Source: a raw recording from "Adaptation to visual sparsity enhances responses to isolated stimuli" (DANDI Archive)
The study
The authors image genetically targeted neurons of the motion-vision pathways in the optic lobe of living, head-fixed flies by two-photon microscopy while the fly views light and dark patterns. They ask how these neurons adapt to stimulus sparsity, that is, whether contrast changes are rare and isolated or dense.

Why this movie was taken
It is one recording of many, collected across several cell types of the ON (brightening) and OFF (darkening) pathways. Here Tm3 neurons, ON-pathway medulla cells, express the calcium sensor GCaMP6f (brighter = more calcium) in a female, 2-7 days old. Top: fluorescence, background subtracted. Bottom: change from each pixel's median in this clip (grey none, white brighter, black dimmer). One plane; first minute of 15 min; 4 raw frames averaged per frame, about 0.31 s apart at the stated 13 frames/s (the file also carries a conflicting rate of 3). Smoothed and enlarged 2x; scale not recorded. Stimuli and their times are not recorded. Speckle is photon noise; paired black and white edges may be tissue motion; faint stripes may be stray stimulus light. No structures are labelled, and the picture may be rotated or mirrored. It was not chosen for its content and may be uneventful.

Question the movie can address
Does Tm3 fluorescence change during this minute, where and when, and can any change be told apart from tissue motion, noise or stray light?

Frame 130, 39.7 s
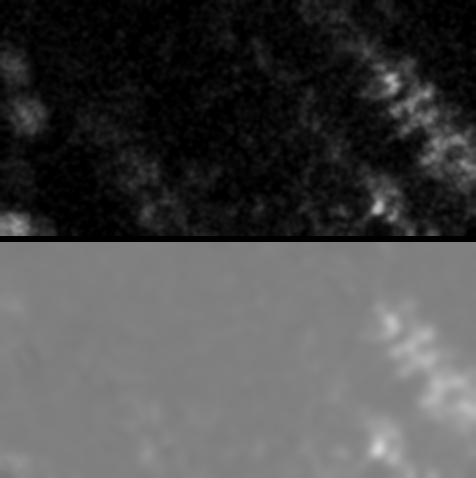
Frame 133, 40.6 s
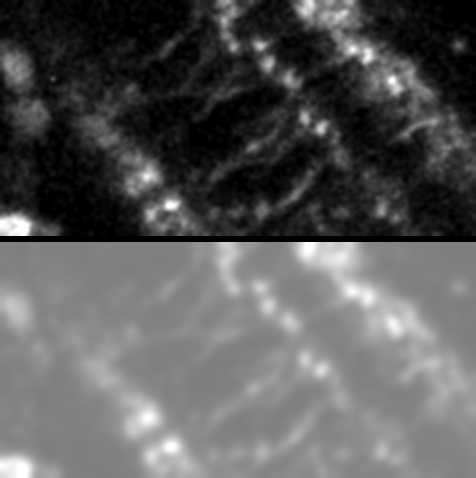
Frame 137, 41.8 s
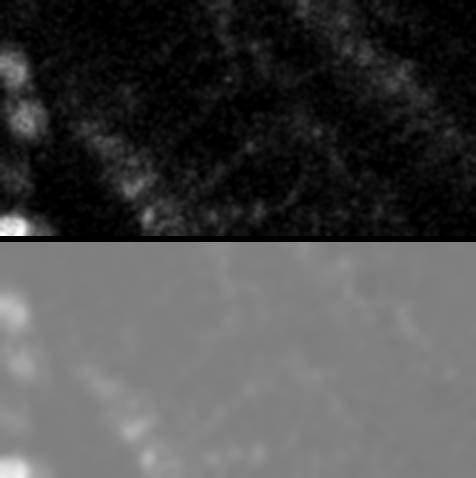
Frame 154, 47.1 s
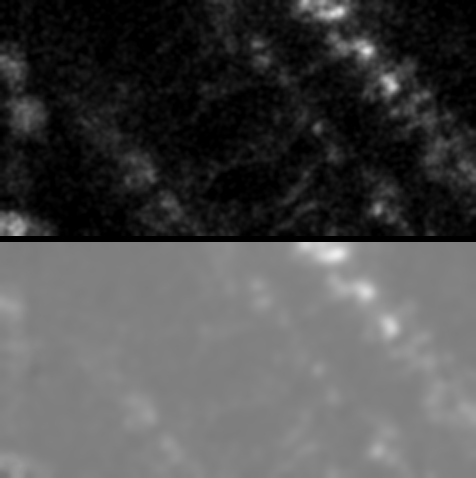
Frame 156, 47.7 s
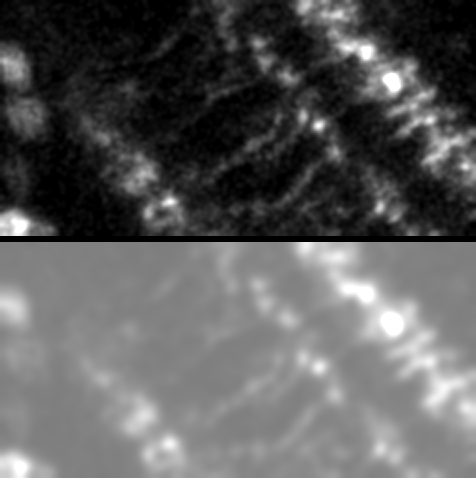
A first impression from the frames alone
Column recruitment order reverses between bursts, in two layers at once. The frames show far-band columns away from the rounded profiles active first at 39.7-40.0 s, with the opposite end strong by 40.6 s. At 46.5-47.1 s the end nearest the profiles leads. At 55.4-56.6 s the order returns to the first pattern. The middle strand largely follows the far band. A fixed delay between columns, a slow indicator or rigid motion would not reverse order. Because medulla columns map visual space, an ON edge moving in different directions at different speeds is the likely cause (inference); successive local increments remain possible. The movie would then hold a retinotopic map of its own stimulus.

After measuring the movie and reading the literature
Fly visual columns light up in stimulus order
Neighbouring columns of a fly's motion-vision neurons brighten one after another, and in one layer the order runs one way in two bursts and weakly the other way in one, most likely because light patterns crossed the fly's view in different directions.

Two things count against the claim and come first. The stimulus record needed to test the cause is absent, and the reversal appears in one layer, not two. In the far band all three claimed bursts have the stated order, two one way and one the other. In the middle strand only two of three do, and the near band shows no reversal either.

Tm3 cells sit in medulla columns whose neighbours view neighbouring points in space (established knowledge). Timing each stretch of the far band on its own peak, the end away from the rounded profiles leads by 1.9 averaged frames in the burst at frame 133 and by 2.9 at 183. At 156 the opposite end leads by 1.05. The signs hold at three thresholds, but without the two bins at the image edge the reversed lag falls to about 0.4 frame, as small as the spread within the early flashes. The reversal is thus weak; the two forward sequences are firm.

Seven of seven earlier bursts rise nearly together (spread 0.41 frame or less), which argues against column latency or indicator kinetics. Image shifts reach about four enlarged pixels on a band some 200 long. Averaging four raw frames and smoothing blur the lags, and could hide whether they are continuous or stepped, but have no direction and cannot reverse an order. Cropping can matter, since the early patch at 156 lies at the image edge. Projection is not involved: this is one plane.

Order was measured in four of five other movies, and three contain both signs. Mi1 is clearest: four of four bursts ordered, two each way. The second Tm3 fly has almost the same time course (r 0.89) and alternating signs, though one burst loses its order away from the ends and another depends on the measure. L3 gives four one way and one weakly the other. Tm3 at 10.9 minutes shows no robust order. The fourth burst here, at 88, is undetermined.

The best explanation is a stimulus sweeping across the field in differing directions. That it moved continuously, was a light edge, or had any given speed is untested; successive stationary increments remain possible. 'A retinotopic map of its own stimulus' goes too far: no receptive fields were measured, and one axis is seen.

The source paper was not found. The nearest opened paper, PMC13211874, drives columnar ON cells with edges in eight directions. Order across columns is what retinotopy predicts. What is left is a possible aid for recovering the missing stimulus, not new biology.

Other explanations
1. Successive stationary local increments, or expanding/contracting patterns: about 0.13. For: same lags at 0.31 s sampling; dim local events precede several bursts. Against: graded order across Mi1. Not excluded.
2. C is a near-synchronous response with one early patch at the image edge, so no true reversal in this movie: about 0.3 (this concerns the size of the finding and is compatible with a sweep). For: most lag lies in two edge bins; middle and near layers show none. Against: sign kept at three thresholds after dropping them, rho 0.64-0.93.
3. Fixed column latency or indicator kinetics: <0.03 as the cause of B and D; 7 of 7 bursts near-synchronous, and Mi1 reverses.
4. Motion or scan timing: <0.03. Shifts up to about 4 px; scan timing is at most 0.25 averaged frame and fixed in sign. It might contribute to the flash spread.
5. Faint early activity shifting half-rise: about 0.1 as material contributor; it makes burst A undetermined.
6. Spontaneous travelling activity: about 0.02; schedule shared with a second fly.

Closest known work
Nearest opened: PMC13211874 (passages). ON and OFF edges moving in eight directions are shown while imaging columnar C2 and C3, which answer ON edges without directional preference; Mi1 receptive fields are mapped with bars. Same: columnar ON cells driven by edges. Differs: no Tm3 column-by-column order in the passages read.
PMC8967382 (passages): ON moving edges with L1 GCaMP6f imaging; differs in cell and question.
PMC8371135 (passages): bars map displaced Tm9 receptive fields, aligned for illustration; OFF pathway.
PMC6823504 (passages): Mi1 at ~13 Hz, position-dependent scan timing; full-field stimulus.
PMC3088675 (abstract only): retinotopic columns of the optic lobe.
Left as new: only that this recording holds such an order, useful for reconstructing a missing stimulus.

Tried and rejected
Unbounded phase correlation gave false 50-px jumps; bounded matching replaced it. Pooling layers erased C's order. Burst A was dropped because half-rise and centroid disagree in sign. No single projection angle aligned the layers: best 25, 110 and 65 degrees for B, C and D. Dropping edge bins shrank C to 0.3-0.5 frame.

